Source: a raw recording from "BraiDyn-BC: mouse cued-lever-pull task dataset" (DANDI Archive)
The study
Water-restricted, head-fixed mice (25 in the dataset) learned over 15 sessions to pull a lever with the right forelimb within 1 s of a tone and hold it for a water drop, while the dorsal cortex was imaged. The collection was made to relate cortex-wide activity to movement and to behavioural change during learning.

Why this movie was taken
It is one recording of many, not chosen for its content: female VG1-GC#66 (VGluT1-Cre::Ai162), awake, training day 14. GCaMP6s in excitatory neurons is imaged through intact skull and reports population calcium, not single cells. Left panel: blue-excited fluorescence. Right panel: blue minus violet dF/F against each pixel's 25th percentile, -5% (black) to +29% (white); some blood-flow signal may remain on vessels. Olfactory bulbs top, visual cortex bottom, left hemisphere left; the picture may be rotated or mirrored. 199 frames, about 0.3 s each (9 raw frames averaged), 0-59.4 s; scale not recorded. Tones: 8.6, 14.6, 45.9, 52.2 s (successful pulls; water 8.9, 15.0, 46.2, 52.7 s), 30.5 s (pull too short), 3.9 and 35.3 s (missed). Other pulls, most with licking: 0.6, 18.1, 22.1, 25.7, 37.9, 42.0, 48.1, 57.4 s.

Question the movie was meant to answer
Does dorsal cortical activity change around tones, pulls, licking and water, and if so where and when?

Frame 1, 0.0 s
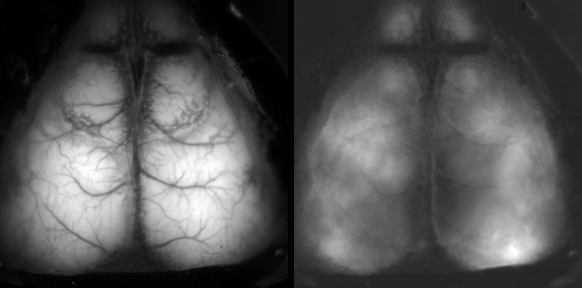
Excitatory neurons across both dorsal cortical hemispheres carry GCaMP6s, which brightens when spiking and synaptic input let calcium in. Each patch sums many cell bodies and their processes, and since GCaMP6s decays over roughly a second, brightness reflects recent activity as well as current firing. Motor areas lie anteriorly, somatosensory areas centrally and laterally, visual areas posteriorly, and retrosplenial cortex along the midline; the olfactory bulbs sit in front. Thalamic input and long-range corticocortical and callosal axons link these areas, so a tone, forelimb pull, lick or water drop could engage several together. The movie tests which ones respond, and in what order, in a mouse with 13 earlier training days.

The cortex is already active before the first listed tone, but unevenly. Posterior-lateral cortex, probably visual, is most active, more strongly in the right hemisphere. Lateral and central sensorimotor territory is moderately raised on both sides, with a medial patch, perhaps limb cortex, more prominent on the left. Posterior medial cortex, including probable retrosplenial cortex, is closer to baseline. A pull is logged at 0.6 s, so preparatory or ongoing movement may contribute, though spontaneous arousal-related activity could look similar. The thin line along the midline sinus is probably residual blood-flow signal.

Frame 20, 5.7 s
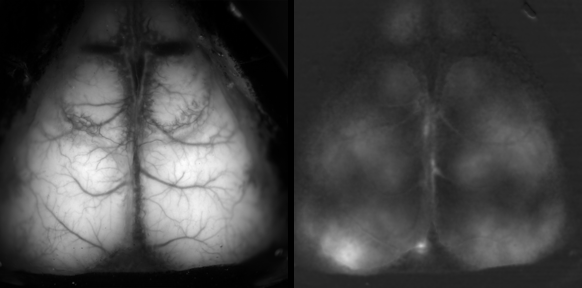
Excitatory neurons in left central sensorimotor cortex, already raised at the start, fire strongly around the untoned pull at 0.6 s. Their GCaMP signal is high at 0.9 s and peaks near 1.5 s at about 28%, while the matching right areas reach only about 16-22%. This bias fits control of, and sensory feedback from, the contralateral right forelimb. The lever moved only briefly and no lick was registered, yet body load averaged 2.8 times its session mean over these 2 s, so whole-body movement and arousal probably drive much of the bilateral part.

By 3.0 s central-medial cortex has lost more than half of this activity and retrosplenial cortex nearly all, while forelimb and lateral territory keep about two-thirds or more. The missed tone at 3.9 s evokes no sensorimotor rise: those areas hold level to about 5 s, then sink, so whatever the mouse heard did not become a pull. Posterior-lateral, probably visual, cortex instead rises on both sides by 5.1 s, and by 5.7 s the left stays high while the right fades; the delay of about 1 s makes a direct tone response unlikely. The midline sinus brightens by 1.2 s and stays raised while cortex quiets. Added blood would darken it, so venous emptying or tissue movement is more likely than delayed blood flow.

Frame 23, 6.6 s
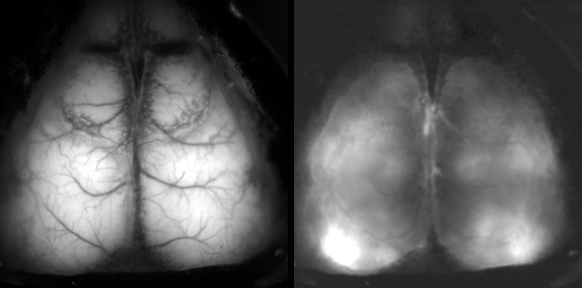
Excitatory neurons across both hemispheres enter a new active state with no listed tone, pull or water drop. Left posterior-lateral, probably visual, cortex leads: its activity changes little until 6.0 s, then climbs to the display limit by 6.3 s. The matching right area follows, clearly raised at 6.3 s and strong by 6.6 s. Lateral sensorimotor cortex, probably including whisker and face territory, rises in the same 0.6 s, more on the left, while medial frontal and especially retrosplenial cortex changes less.

The olfactory bulbs fade slightly as cortex brightens, which argues against a uniform illumination change. Callosal axons could carry activity from left to right visual cortex, but shared thalamic or neuromodulatory drive could also recruit both sides with different delays. In other awake mice, whisking, facial and body movements accompany brain-wide changes in neural activity (PMC8802326). Here body load averages 1.5 times its session mean across 6-8 s, twice the preceding 2 s, so movement without lever or lick contact is a probable driver. Because the next tone comes only at 8.6 s, this rise is not a tone response.

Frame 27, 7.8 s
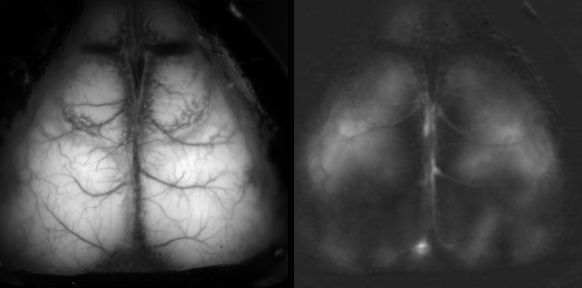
Excitatory neurons are leaving the uncued active state, and posterior areas drop out first. Left probable visual cortex is still saturated at 6.9 s, falls steeply by 7.2 s and is near baseline by 7.8 s. The right visual core follows about 0.3 s later and keeps a weak residual band. Lateral sensorimotor cortex instead peaks around 6.9-7.2 s and fades more slowly. By 7.8 s the remaining activity is bilateral, in anterolateral sensorimotor cortex, probably face or forelimb territory, and in frontal motor cortex, more on the left.

A loss this fast with GCaMP6s suggests that posterior firing nearly stopped, probably through withdrawal of shared drive or local inhibition, although imperfect blood-flow correction could steepen it. The slower anterior decline could reflect continuing orofacial or postural movement: body load is above its session average across 6-8 s, although the lever and lick sensors register nothing. A spot near the posterior sinus junction is already back at its earlier level by 6.9 s, while cortex is still at its peak, and then holds steady. It therefore does not track local firing with a delay, and slow venous or tissue change is more likely.

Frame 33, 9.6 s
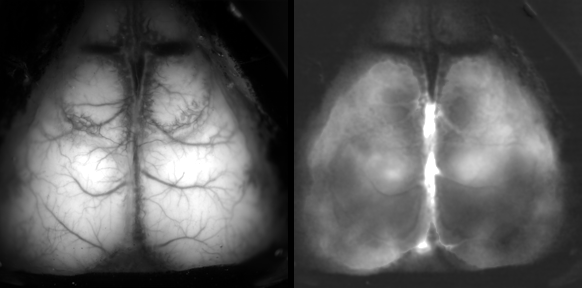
Excitatory neurons first fall nearly silent, then join a rapid bilateral response around the successful trial. The lateral sensorimotor activity left over from the uncued state is almost gone by 8.4 s, so the 8.6 s tone reaches a quiet cortex. Medial frontal, probably motor, and retrosplenial areas show the first rise at 8.7 s, as the pull begins, although retrosplenial cortex was already faintly distinct at 8.4 s. Activity spreads across both hemispheres by 9.0 s and climbs steeply by 9.3 s, strongest in paired central-medial patches, probably limb or trunk somatosensory cortex, and in anterolateral sensorimotor cortex.

Unlike around the 0.6 s pull, the right side leads: at 9.6 s its anterolateral forelimb and face territory has reached about 20%, against 11-14% on the left. Right-forelimb control alone therefore cannot explain this first second. The mouse is already licking, and posture, tongue and jaw movement or arousal probably add to it. Tone, pull and water fall too close together to separate here. The midline sinus brightens abruptly at 8.7-9.0 s, as the lever moves and before most of cortex, so delayed blood flow cannot be its explanation; movement-related venous emptying or tissue displacement is possible.

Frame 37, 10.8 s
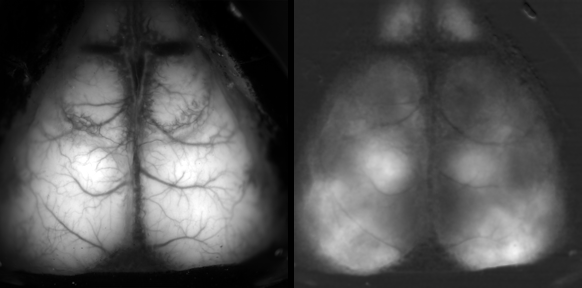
Excitatory neurons shift from the broad sensorimotor response to a more posterior pattern as the mouse stops licking and lets go of the lever. Left limb cortex becomes dominant late: its central-medial patch, probably limb or trunk somatosensory cortex, builds to about 28% at 10.2-10.5 s against 20% on the right, and its forelimb territory peaks at 10.2 s as well. The lever is released at 10.1 s, just after the last lick at 9.9 s, so sensory feedback from release or from repositioning the right limbs is a natural explanation, although the limbs were not tracked.

Frontal and anterolateral cortex fades by 10.8 s, consistent with the end of licking and pulling. Meanwhile, probable visual cortex rises on both sides, most steeply after 9.9 s, ending strongest on the right, while retrosplenial cortex stays low. This resembles the uncued state near 6.6 s, so movement or internal drive is as plausible as a reward effect. The olfactory bulbs also rise from 10.2 s, perhaps through renewed sniffing or blood-flow change. The sinus signal collapses between 9.9 and 10.5 s, with lever release, while nearby limb patches are at their peak, supporting a movement-related vascular or tissue origin.

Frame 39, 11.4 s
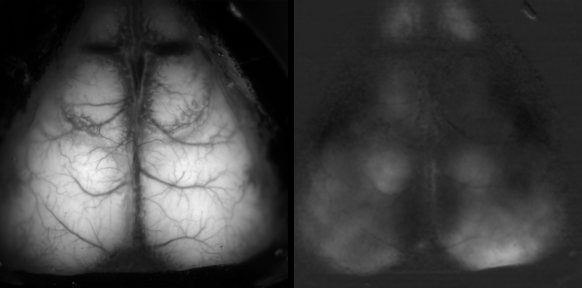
Excitatory neurons across both hemispheres are shutting down together about 2 s after the water drop and 1 s after lever release and the last lick, with no new tone or listed pull to sustain them. Frontal and anterolateral sensorimotor cortex, already fading, reaches baseline first, and parts of lateral cortex dip about 3% below it by 11.4 s. The paired central-medial patches, probably limb or trunk somatosensory cortex, fall steeply but stay distinct, the left still slightly stronger.

Left probable visual cortex loses about half of its remaining activity between 11.1 and 11.4 s, while the right keeps a strong band along its posterior edge. The right side also outlasted the left at 7.8 s, so the hemispheres can leave a shared active state at different rates, perhaps through unequal local or thalamic drive. The olfactory bulbs fade more slowly than frontal cortex.

The midline sinus keeps declining with cortex and only looks distinct because its surroundings dim faster, so it gives no sign here of a delayed blood-flow response. Incomplete blood-flow correction could still deepen the lateral dip.

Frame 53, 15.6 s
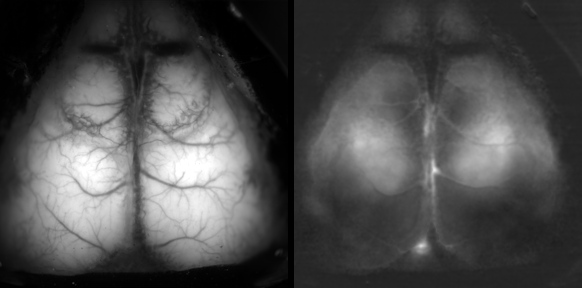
Excitatory neurons repeat the bilateral sensorimotor response in the second successful trial, again from a quiet limb cortex but after an early medial phase. Left central-medial cortex, probably limb or trunk somatosensory, briefly reactivates at 12.6-12.9 s without a listed event. Probable visual cortex then falls below baseline by 13.5 s, deepest on the right, and lateral cortex follows by 14.1 s, reflecting low firing, imperfect blood-flow correction or both.

Retrosplenial and medial frontal cortex rise first, in the frame from 14.4 to 14.7 s that ends with the 14.6 s tone, while limb and lateral cortex is still suppressed. Retrosplenial activity strengthens at 14.7 s, as the pull begins. This medial lead resembles the first trial and may reflect alerting or preparation, possibly starting before the tone. Activity is widespread by 15.0 s, when water arrives, with a slight left sensorimotor lead that fits right-forelimb control. By 15.6 s, central and lateral sensorimotor areas are strong on both sides, the right now at least equal, while visual and retrosplenial cortex have faded. Licking, which starts at 14.8 s, or posture could recruit the right side.

The midline sinus is already intense at 15.0 s, before the sensorimotor areas reach their 15.6 s level, which again favours movement or rapid venous change over delayed blood flow.

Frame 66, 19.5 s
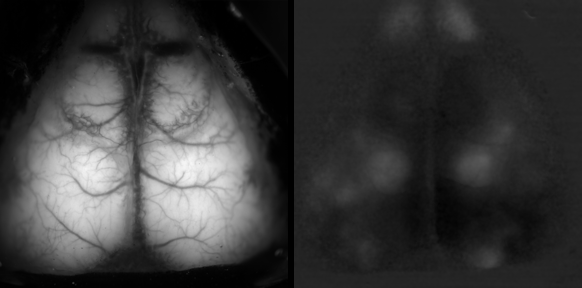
Excitatory neurons sustain the sensorimotor response for as long as the mouse holds the lever and licks, then answer another pull with about half that activity. The lever is held until 16.6 s and licking ends at 16.5 s; central-medial patches, probably limb or trunk somatosensory cortex, stay strong to 16.8 s and fall to half by about 17.7 s. Left forelimb territory pulls ahead at release, near 22% against 13% on the right at 16.8 s, as it did when the lever was released in the first trial. Frontal motor cortex fades sooner, so the lasting activity may be feedback from holding, licking or limb repositioning.

The untoned pull at 18.1 s meets a declining cortex, which has reached about 5% by 18.0 s. Limb and forelimb activity then rises again to 10-12% by 18.6-18.9 s on both sides, slightly stronger on the right, before shrinking to two faint patches by 19.5 s. This short, licked pull therefore recruits the same areas without the strong left bias seen around 0.6 s; pull duration, vigour or arousal may set its size.

The midline sinus brightens sharply at 18.3 s while cortex is weak and is gone by 18.6 s. This timing favours pull-related tissue movement or rapid venous change over blood flow driven by local activity.

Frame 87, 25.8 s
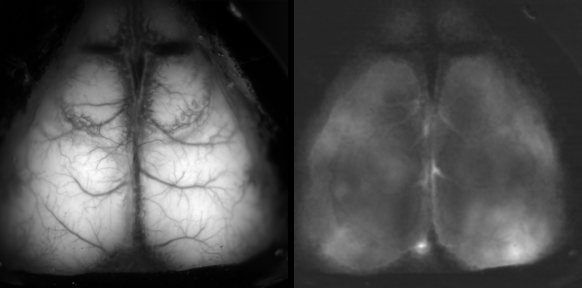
Excitatory neurons switch between opposing medial and lateral patterns, then answer two more pulls differently. At 20.4 s medial frontal and retrosplenial cortex are active on both sides while lateral and visual areas lie below baseline, deepest on the right. No event is logged then and body load is low, so this is probably an internally generated, quiet-rest pattern.

After a cortex-wide dip near 21.0 s, activity is nearly flat by 21.6 s. The 22.1 s pull raises sensorimotor cortex from 22.2 s, and by 22.8 s activity is widespread, strongest in left central cortex, which fits right-forelimb control and feedback. By 23.7 s sensorimotor areas have faded but visual cortex stays active, especially on the right; by 24.6 s central and medial frontal cortex is below baseline.

At 25.8 s, as the next pull begins, frontal and lateral cortex rises with little left bias, while right visual cortex was already active. Sinus and tributaries are bright here but barely changed, by under 3%, at any moment around the 22.1 s pull. A sinus flash is therefore not obligatory, and cortex can answer a pull without it, although some vascular or movement signal may still add to this broad rise.

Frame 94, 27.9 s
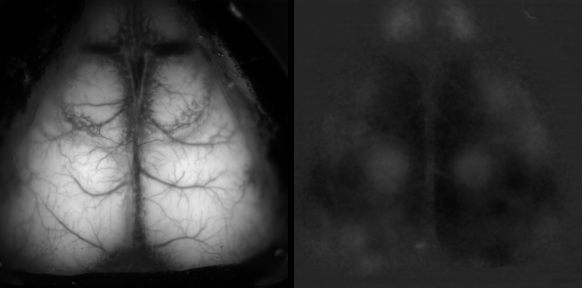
Excitatory neurons answer the 25.7 s pull in sequence, then fall silent about 1 s after the lever is released. The broad rise grows through 26.1 s and persists at 26.4 s, after most of the sinus signal has gone, so it is probably neuronal rather than vascular or movement-related. The central-medial patches, probably limb or trunk somatosensory cortex, emerge after pull onset and stay strong to 27.0 s, matching the lever hold and licking that end at 26.9 s. The left is only about 2 points ahead, so posture, licking or bilateral limb movement probably adds to right-forelimb control and feedback.

Right visual cortex, active first, fades by 27.0 s, while the left peaks later and lasts longer. At 6.6 s the left led and left first, so whichever side starts first may finish first, rather than one hemisphere being inherently slower.

By 27.9 s medial frontal and right posterior cortex lie below baseline, with only faint patches remaining. The olfactory bulbs rise from 26.4 s and outlast cortex, perhaps through sniffing or slower blood-flow change.

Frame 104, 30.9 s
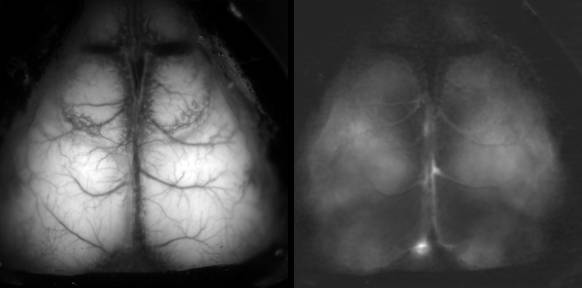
Excitatory neurons pass from near-silence through a medial-posterior state into a broad response around the too-short pull. By 28.5 s the central-medial patches have almost gone and most cortex lies below baseline, so firing is probably low, though incomplete blood-flow correction may deepen the dip. Left visual cortex revives first, at 28.8 s, while the right is at its lowest. By 29.4 s both visual areas and retrosplenial cortex are active while lateral cortex stays suppressed, resembling the probable quiet-rest pattern at 20.4 s, although visual cortex now takes part.

Lateral cortex recovers by 30.0 s and is raised on both sides at 30.3 s, largely before the 30.5 s tone, suggesting arousal or movement preparation. By 30.9 s sensorimotor areas are strong on both sides while retrosplenial cortex remains comparatively weak. Since this pull failed, early bilateral recruitment apparently does not require water. The sinus, dark at 30.3 s, is now intense, again fitting a vascular or tissue-movement signal tied to pulling.

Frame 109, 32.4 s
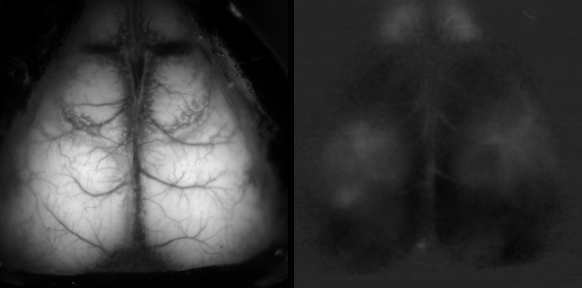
Excitatory neurons in sensorimotor cortex carry the response on after the failed pull, then shut down as they did once the lever was released in the rewarded trials. The central-medial patches, probably limb or trunk somatosensory cortex, strengthen on both sides to about 31.5 s, just after the lever is released at 31.3 s, which fits feedback from holding, releasing or shifting posture. They weaken by 32.1 s and are faint by 32.4 s. Activity reaches half its peak about 1.0 s after release, the same as in the first two rewarded trials. The shorter response after this tone is therefore explained by a hold and licking bout of only 0.6-0.7 s, against 1.0-1.8 s in those trials, without needing a separate effect of water.

Left visual cortex fades by 31.5 s, while a right posterior patch lasts to 31.8 s. A small left posterior-lateral focus, perhaps higher visual or posterior barrel cortex, stands out by 31.8 s and outlasts the visual areas.

The olfactory bulbs rise from 31.8 s as cortex falls, as after earlier pulls, perhaps through sniffing or slower blood-flow change. The sinus signal vanishes by 31.5 s, at the sensorimotor peak, again separating it from local firing.

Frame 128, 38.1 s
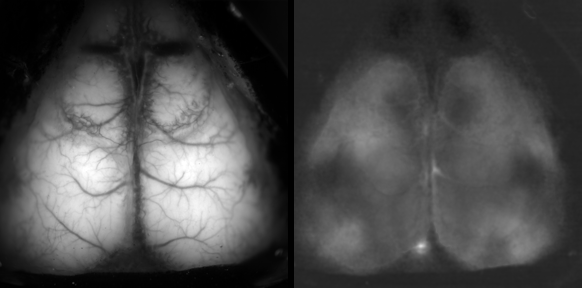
Excitatory neurons alternate between visual-medial activity and near-silence, miss a tone, then join a broad response at the next untoned pull. Both visual areas fire strongly by 34.2 s, more on the right, while left central-medial, probably limb or trunk, cortex dips below baseline. Near the 35.3 s tone, visual cortex has largely faded, and medial frontal and retrosplenial cortex stand out above suppressed limb territory, resembling the probable quiet-rest state at 20.4 s. By 36.3 s most cortex is below baseline, so the missed tone again recruits no sensorimotor response; disengagement is one possible reason.

By 37.2 s visual and retrosplenial cortex are strong again, now with a left visual bias. At 38.1 s, just after the 37.9 s pull, visual activity has dropped while frontal, lateral and limb areas have risen on both sides. The similar visual burst at 34.2 s led to no logged pull, so this state is probably not specific movement preparation. The sinus, dark during both visual bursts, lights up only at the pull, again favouring movement or venous change.

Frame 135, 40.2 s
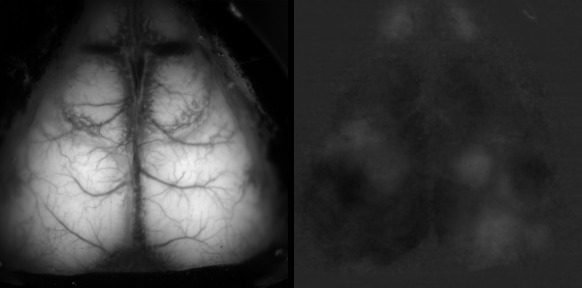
Excitatory neurons answer the untoned 37.9 s pull in sequence, then fall silent together. Activity in left central cortex starts in its anterolateral part, probably forelimb territory, and by 38.7 s extends strongly into the posteromedial patch, probably hindlimb or trunk. The right patch lags and is smaller, and both peak near 39.0 s. This early left bias fits right-forelimb control and feedback, while the later bilateral phase suggests postural adjustment or licking, which continues to 39.2 s.

Visual cortex fades through the sensorimotor peak. By 39.9 s frontal activity has nearly gone and the right limb patch slightly exceeds the left; at 40.2 s it and a right posterior patch linger. The side that starts first again finishes first. The lever is held for 1.4 s without water, and activity reaches half its peak 2.1 s after pull onset. The rewarded 1.3 s hold at 8.8 s took 2.3 s, so a pull of similar length outlasts this one very little when water is given. Limb activity therefore follows the length of the movement rather than water itself.

The olfactory bulbs rise from below baseline and outlast most of cortex, as after earlier pulls. The sinus signal is nearly gone by 38.4 s, before the neuronal peak, again pointing to pull-related movement or venous change.

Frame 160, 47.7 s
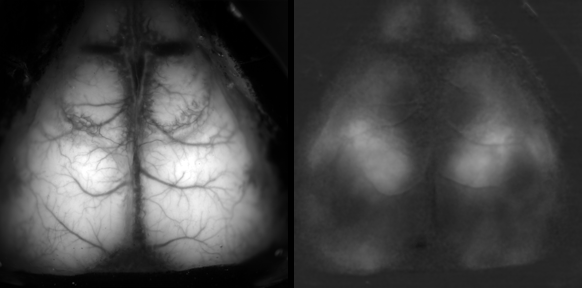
Excitatory neurons move from a medial state into a pull response, fall quiet anteriorly, then mount a stronger rewarded response. At 41.4 s medial frontal and, more weakly, retrosplenial cortex are active while limb and visual areas lie below baseline, only 0.6 s before an untoned pull. My "quiet-rest" label for this pattern was therefore too strong: it does not by itself mean the mouse is unready to move.

By 42.6 s sensorimotor cortex is active on both sides without clear left dominance; visual cortex joins by 43.2 s, and from 43.8 s only right posterior areas remain weakly active. The 45.9 s tone reaches a quiet limb cortex, but right visual cortex is already climbing, from about 7% at 45.6 s to 15% at 46.2 s, so this trial starts from a posterior state rather than silence. Frontal, lateral and limb areas are raised on both sides by 46.5 s, with at most a point or two of left lead in limb cortex and none in frontal or lateral cortex.

At 47.7 s, 1.5 s after water, frontal activity is unchanged while both limb patches have strengthened. The lever is held to 47.6 s and licking continues, so holding, drinking and posture probably sustain them. The sinus, intense at 46.5 s, goes dark at lever release while limb activity stays strong, again separating it from local firing.

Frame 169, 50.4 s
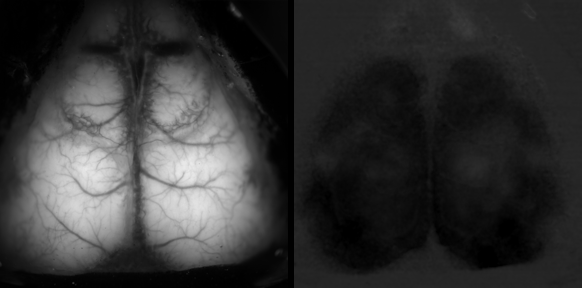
Excitatory neurons hold the post-reward limb response through the 48.1 s pull, then pass through a brief posterior state into cortex-wide suppression. Both central-medial patches, probably limb or trunk cortex, are already strong at 48.0 s and change little by 48.6 s. The mouse licks continuously from 46.1 to 48.6 s, so drinking and limb movement already engage these neurons. The overlap also means this trial cannot show that drinking alone prolongs activity.

The posteromedial limb core then grows to its highest level of the episode at 49.2 s, about 20% on the right and 16% on the left. This is 0.6 s after lever release and the last lick, so repositioning of the limbs or body may drive it; body load is 1.7 times its session average across 48-50 s. By the same time visual and surrounding posterior cortex has joined on both sides, with a right posterior-lateral focus.

Frontal cortex drops out by 49.8 s, and by 50.4 s nearly all cortex is below baseline, deepest posterolaterally. Shared drive has probably been withdrawn, though imperfect blood-flow correction may deepen the dip. The olfactory bulbs stay near baseline, arguing against uniform dimming.

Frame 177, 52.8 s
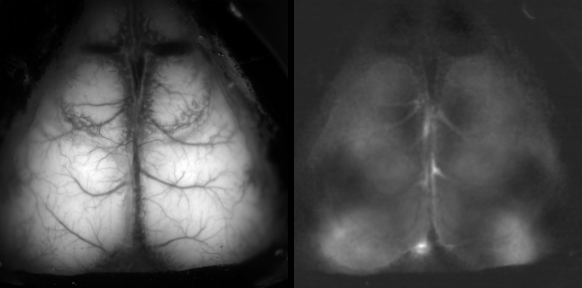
Excitatory neurons emerge from suppression through a posterior burst, then answer the successful trial in a medial-to-lateral order. A right visual focus appears at 50.7 s. By 51.0-51.3 s both visual areas are active, the left more extensively, while limb cortex lies below baseline, deepest on the left. The visual cores then fade before their rims, so primary visual cortex probably quiets before its neighbours.

Limb cortex is still suppressed when the 52.2 s tone sounds, but retrosplenial cortex climbs from about 3% to 7% within 0.3 s of it, before the lever moves at 52.5 s. By 52.5 s retrosplenial, visual and frontal cortex have risen while limb cortex has only returned toward baseline. By 52.8 s, just after water, limb and lateral areas rise as retrosplenial cortex fades. An early medial rise also came near the tone in the first two rewarded trials, so it may reflect alerting or movement initiation, though retrosplenial cortex was again faintly distinct beforehand. Limb activity probably adds movement feedback.

The sinus is intense by 52.5 s, before limb activity builds, again favouring pull-related movement or venous change.

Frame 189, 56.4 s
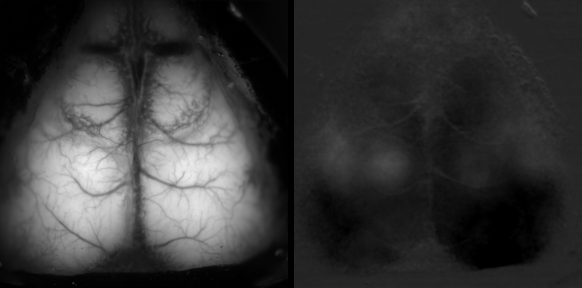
Excitatory neurons in limb cortex turn the trial's early posterior and frontal activity into a long post-reward response, then fall quiet. From 53.4 s the central-medial patches, probably limb or trunk cortex, build on both sides as visual cortex fades. A lateral strip, perhaps orofacial cortex, is also raised, more on the right, and could reflect licking, which lasts from 52.4 to 54.2 s. The right side leads at 54.0 s, but by 54.6 s the left matches it, concentrated in a posteromedial core.

Both patches are still distinct at 55.8 s, about 3 s after water. The lever was held to 54.2 s and the last lick came then too, yet body load stays at 1.7 times its session average across 54-56 s. Continued body movement can therefore account for the later part, so the trial does not show that drinking itself sustains limb activity. The left side led slightly at 53.4 s yet also lasts longest, so my "earlier side fades first" pattern is not a rule.

By 56.4 s posterior cortex lies below baseline, deepest on the right, through low firing or imperfect blood-flow correction. The olfactory bulbs again rise late, and the sinus signal is nearly gone by 54.0 s while limb activity is strong.

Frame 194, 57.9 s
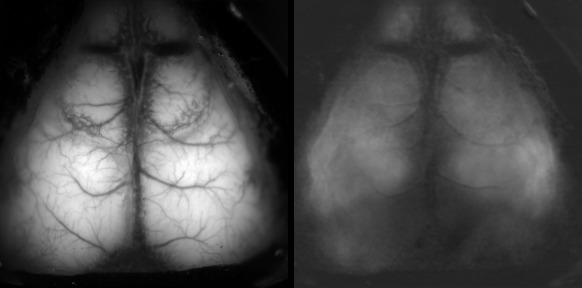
Excitatory neurons leave suppression through a lateral-first response around the untoned 57.4 s pull. Posterior suppression lifts by 57.0 s, after a faint retrosplenial rise, while the residual left limb patch fades. By 57.3 s lateral cortex is rising on both sides, though frame averaging means this may include pull onset. By 57.6 s frontal cortex has joined and far-lateral cortex, probably whisker or face territory, is strongest, especially on the right. The paired limb patches then strengthen by 57.9 s, while retrosplenial and right visual cortex stay low.

The olfactory bulbs begin rising at 57.0 s, before the pull and most of cortex, so my repeated description of their rise as late does not hold in general. Sniffing and whisking could link bulb and lateral activity, with limb feedback following; neither is logged. The lack of left dominance again argues against right-forelimb drive alone.

The sinus flashes only at 57.6 s and is gone as limb activity grows, fitting movement or venous change.

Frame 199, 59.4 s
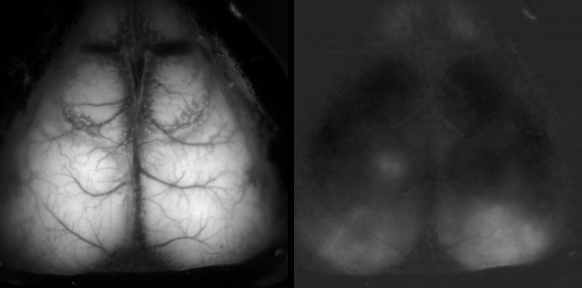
Excitatory neurons carry the 57.4 s pull response into posterior cortex, then shut down from front to back. Visual and retrosplenial cortex, quiet at 57.9 s, join abruptly by 58.2 s, with left posterior-lateral visual cortex strongest; the right overtakes it by 58.5 s. A posterior phase also followed the 22.1 s pull, so shared arousal or thalamic drive is more likely than a visual stimulus.

Frontal and lateral activity collapses by 58.8 s and lies below baseline by 59.4 s, through low firing, imperfect blood-flow correction or both. The limb patches shrink to cores, and only the left remains by 59.1 s. Limb activity halves about 1.2 s after lever release, as after other pulls with or without water, so its brevity reflects a hold of only 0.4 s rather than the missing reward. The left bias could reflect right-limb feedback.

At 59.4 s the right visual core, probably primary visual cortex, strengthens while its posterior rim and the left side fade. This looks like fresh local recruitment, so the recording ends with cortex entering another posterior state. No tone, pull or lick explains it, although body load in these last seconds is slightly above average.

